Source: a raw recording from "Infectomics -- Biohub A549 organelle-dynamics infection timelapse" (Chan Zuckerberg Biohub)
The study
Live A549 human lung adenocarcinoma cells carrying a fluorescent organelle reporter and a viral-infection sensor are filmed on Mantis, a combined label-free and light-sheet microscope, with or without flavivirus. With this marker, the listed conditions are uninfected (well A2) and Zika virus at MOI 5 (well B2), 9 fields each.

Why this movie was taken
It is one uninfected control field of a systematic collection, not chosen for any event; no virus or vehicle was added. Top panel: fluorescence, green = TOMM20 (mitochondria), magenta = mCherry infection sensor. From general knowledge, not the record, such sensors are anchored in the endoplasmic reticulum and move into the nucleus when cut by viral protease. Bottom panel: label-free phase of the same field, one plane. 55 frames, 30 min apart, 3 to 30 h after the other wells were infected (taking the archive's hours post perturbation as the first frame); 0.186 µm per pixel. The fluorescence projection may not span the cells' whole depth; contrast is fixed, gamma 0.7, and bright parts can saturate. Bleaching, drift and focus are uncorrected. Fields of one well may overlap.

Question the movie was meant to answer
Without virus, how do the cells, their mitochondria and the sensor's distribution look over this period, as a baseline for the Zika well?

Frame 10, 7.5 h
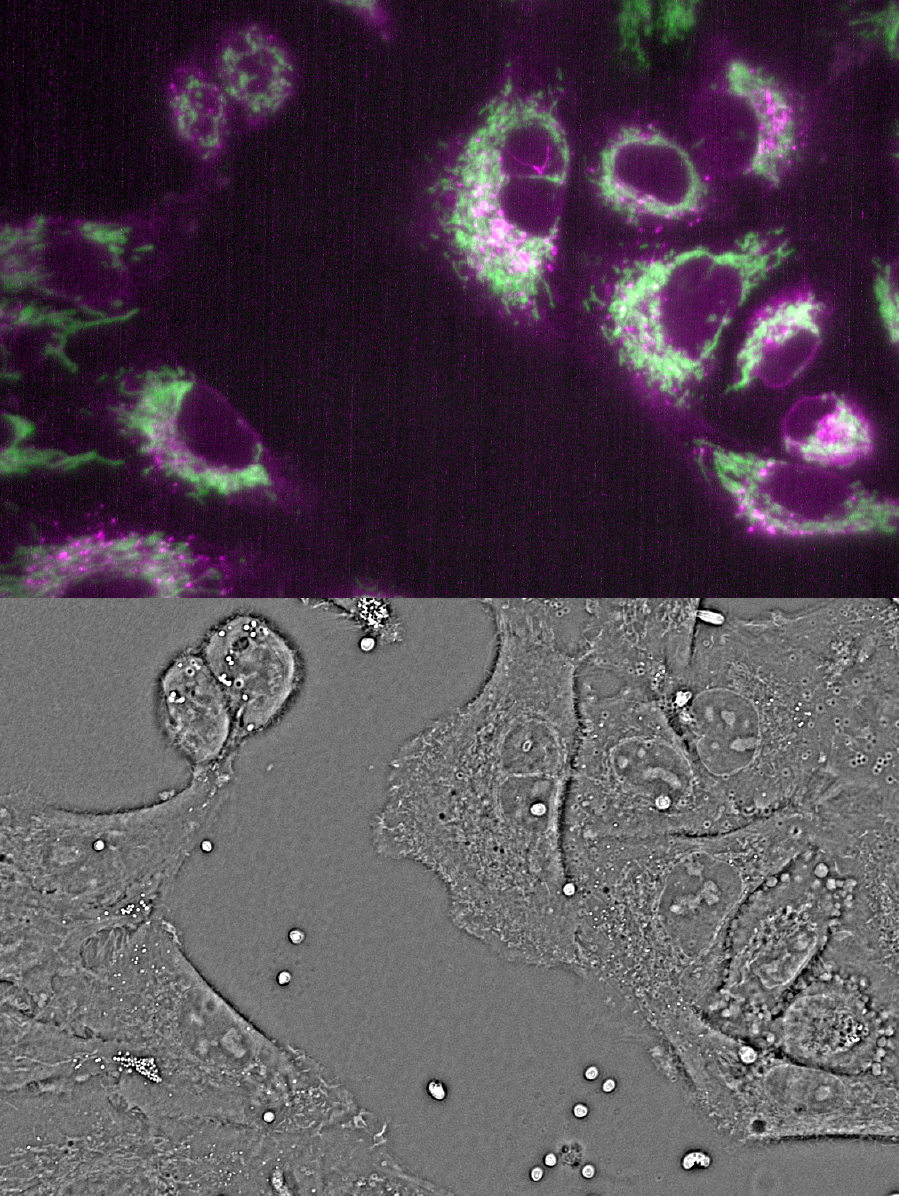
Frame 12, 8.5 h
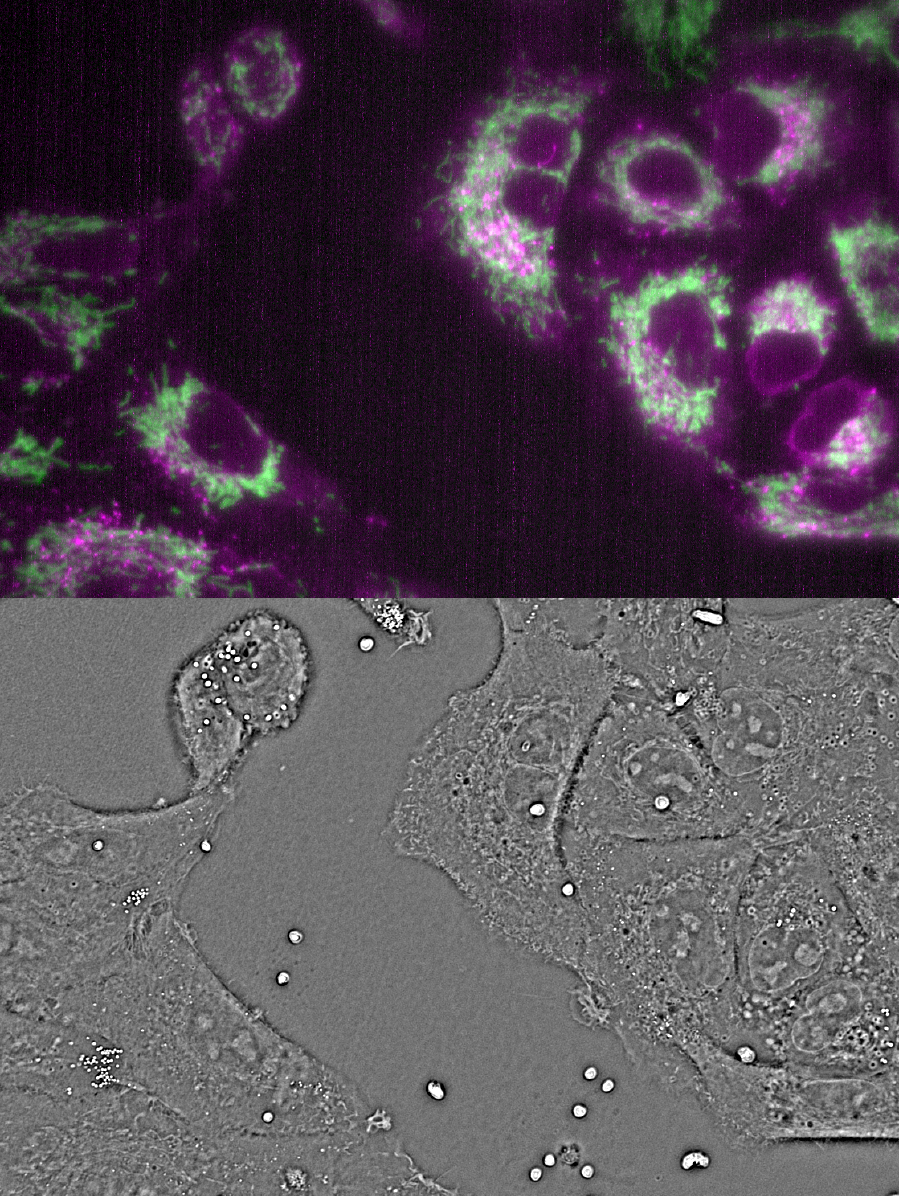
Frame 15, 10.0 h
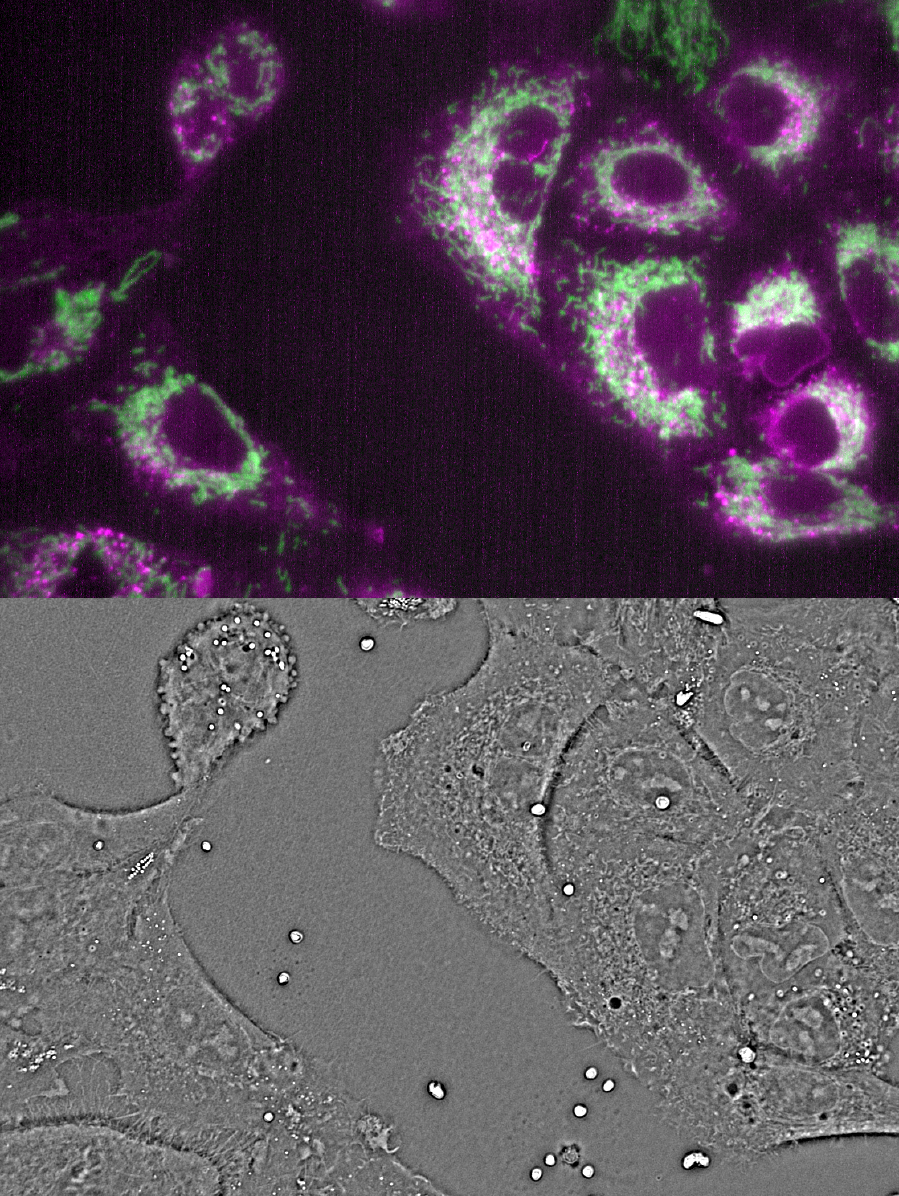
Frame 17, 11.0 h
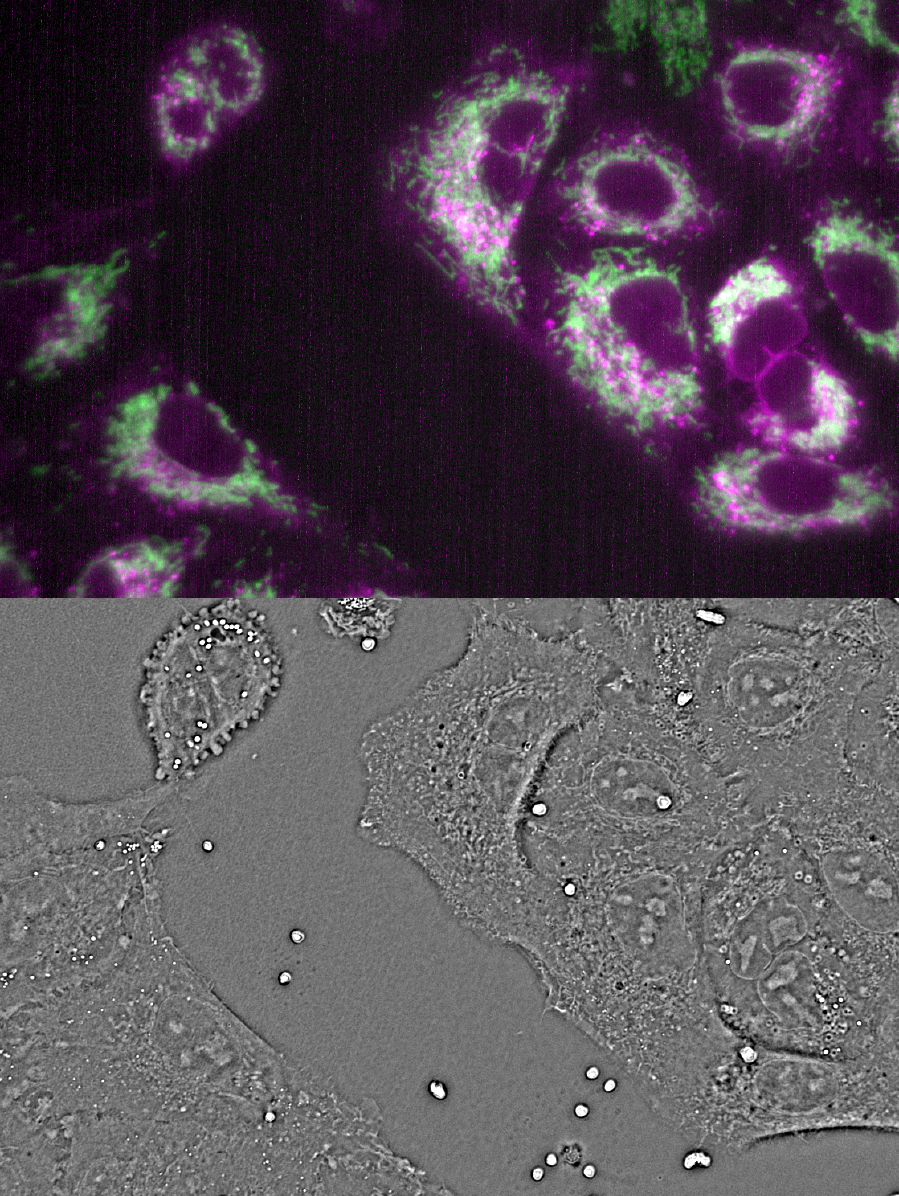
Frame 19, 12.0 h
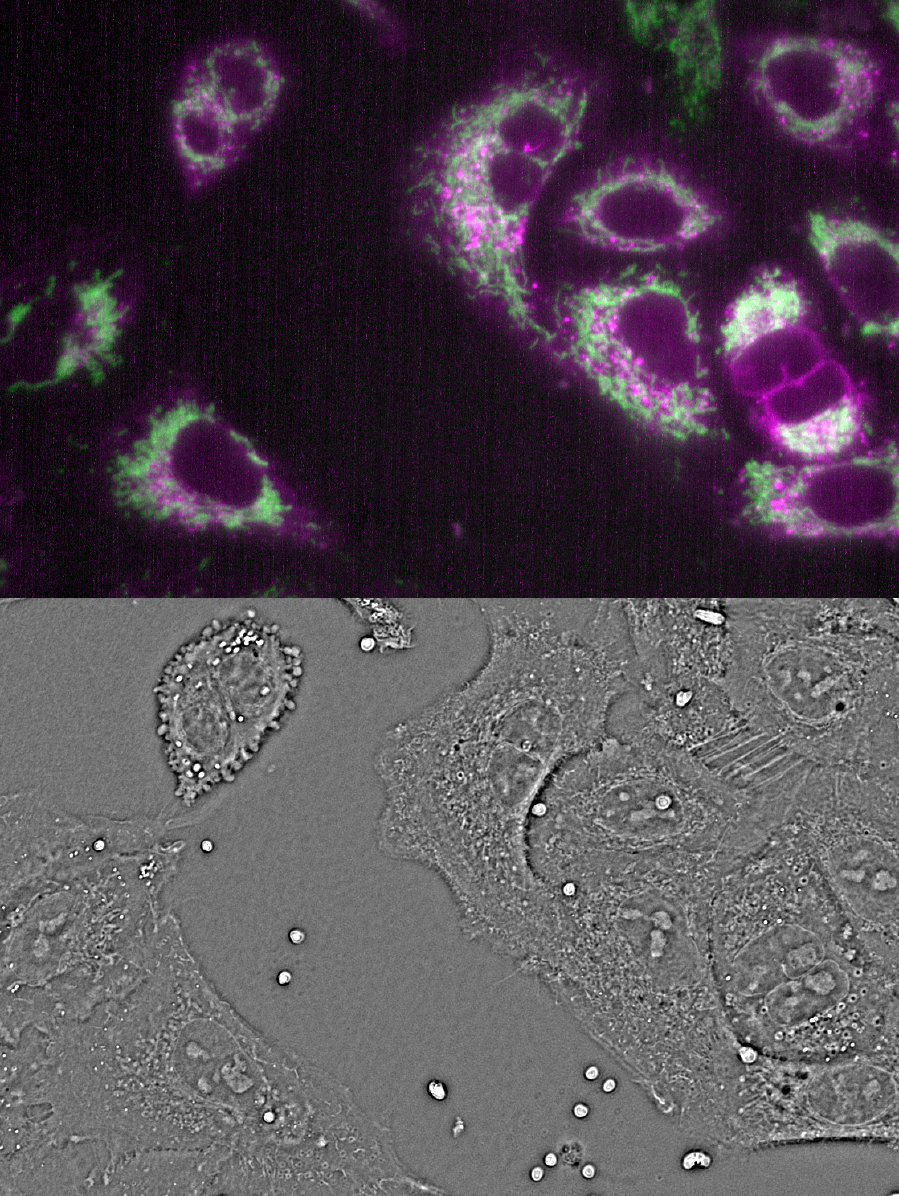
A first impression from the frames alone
A sensor-positive streak persists across the front cell's nucleus for over 20 h and becomes a bright knob with a stalk. Seen: a thin branched mCherry line crosses the upper nuclear profile at 7.5 h. A short bright streak in about the same place is visible again in many frames from 11 h, for example 13-16.5, 18-19.5, 21.5-23.5 and 26-30 h. Late in the movie it is a compact bright knob with a short stalk, and it moves with the nucleus. TOMM20 does not share its shape, and no other nucleus in the close-ups carries anything similar for so long. The notes called it a fold but did not follow its persistence or late brightening. Established: ER and nuclear envelope can invaginate deeply into nuclei as nucleoplasmic reticulum, and ER-anchored proteins can stack into whorls. Inference: this could be a stable envelope invagination or cleft between lobes that slowly accumulates ER sensor, perhaps linked to this cell's double or lobed nucleus and failure to divide. An aggregate trapped in a fold is the main alternative. A scorer measuring nuclear mCherry would count it as nuclear signal without virus.

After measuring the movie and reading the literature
Long-lived sensor streak over a control cell's nucleus
In one uninfected lung cancer cell, a thin sensor-bright line over one of two touching nuclear profiles lasts almost the whole recording and ends as a bright knob with a stalk; it is probably a stable infolding of the nuclear envelope, but depth was not available to prove it.

What cannot be settled comes first: these are projections, so whether the streak lies inside, above or below the nucleus is untested. A projection or focus change could make a structure in the cleft look intranuclear, and could cause part of its dimming and brightening. It could not easily create one line of similar shape for a day.

The finding is one streak in one uninfected cell, 1 of 6 fields looked at. A narrow mCherry line overlies the upper of two adjoining nuclear profiles. It is faintly present from about 3.5 h, earlier than the first reader wrote, and is seen in every frame to 30 h. At 7-7.5 h it is a V with its apex on the septum and an arm crossing the upper profile. It shortens to a hook about 5 um long, and late in the movie the septum end becomes a knob.

It brightens, but unevenly. Summed excess is 40, 50, 30, 55 and 119 in successive epochs, so most of the gain comes in the last 4.5 h, when the cell as a whole also brightens. Scaled to two regions of the same cell the gain is about two- to threefold, and other puncta do not gain contrast. A quarter of the late pixels are clipped. "Slow accumulation" is therefore too strong; "late brightening" is safe. Co-movement with the nucleus is supported by eye and by a correlation near 0.6, but that centre estimate was not independent. TOMM20 shows no matching line, though green is raised beside the knob in 10 of 46 frames.

The likeliest reading is a nuclear-envelope infolding with later local build-up of sensor. Such infoldings contain ER proteins and are known to be stable in interphase, and ER-targeted reporters can form membrane-wrapped nuclear bodies. An aggregate in a fold, or a structure in the cleft, remains possible.

The branched form was not seen in 0 of 5 other movies' exceptions: none of the five showed it in the frames sampled. Two of five had compact bodies. In A_2_002001 a dot over a nucleus grows fourfold from 16.5 to 30 h. In the Zika field a daughter nucleus carries sensor and mitochondria after a filmed division, later a dot. These look different, and a shared cause is not shown.

The link to failed division is untested. Practically, compact sensor signal over a nucleus occurred without virus here, whereas many Zika-field nuclei late in the movie fill diffusely. A z-series with lamin and DNA stains would decide.

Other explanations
1. Sensor aggregate in or beside a fold, about 22% as the whole explanation and plausible for the late knob. For: in A_2_002001 a round dot over a nucleus grows from summed excess 6 to 25 over f28-55 (8 of 10 sampled frames usable), and one neighbouring nucleus shows a dot late. Against: early thin, V-shaped form.
2. Tubule, vesicles or other structure above or below the nucleus, or in the cleft, about 15%. For: projected mitochondria overlie these profiles at f1-7, the knob lies at the septum, and green is raised there in some frames. Against: a similar shape held while overlying mitochondria come and go.
3. Cytoplasm trapped at an earlier mitosis, about 3%; this cell's mitosis was not filmed. In B_2_000002 sensor and mitochondria lie over a daughter nucleus soon after division (f7-10) and become a dot still seen at f54. Its signal does not grow steadily (17 at f8, 7-24 between, 12 at f54).
4. Noise, debris or repeated frames: excluded; a bead stays fixed while the streak moves.

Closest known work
Nearest: PMC9243388 (opened at passages), review of nucleoplasmic reticulum, citing Fricker 1997 (tubes with ER proteins) and Broers 1999 (highly stable in interphase). Same: tubular, ER-marker-positive, long-lived. Left as new: only the late knob at the septum end, in one cell.
PMC12143881 (opened at passages): ER-targeted misfolding reporters form intranuclear bodies surrounded by ER membrane, largely unchanged in interphase and cleared in mitosis. Differs: misfolding luciferase or Halo reporters, no V-shaped streak described in the passages read.
PMC5547041 (opened at passages): nascent lamins and phospholipids enter forming invaginations. Differs: drug-induced.
PMC9640912 (opened at passages): comparable ER-anchored flavivirus protease reporter; mock cells show no rise in nuclear signal. No streaks in the passages read.
PMC9066052, PMC6349838 (abstracts only): ER ensheathing of misaligned chromosomes; droplets growing in type I nucleoplasmic reticulum.

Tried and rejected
First automatic tracker was seeded wrongly and followed cytoplasm (discarded). Hand seeds replaced it. First dot tracker in A_2_002001 lost its target and crashed; the hand-seeded rerun has bad points at f31 and f37 there and f16 in the Zika body. A lined nucleus in A_2_000000 at f15 was checked as a second case: the mark was gone at f16. Single-frame spots over other nuclei of the main movie (f1 and f50) were not followed. Not done: automated survey of all nuclei, nuclear outline tracking independent of the streak, and raw z-stacks.

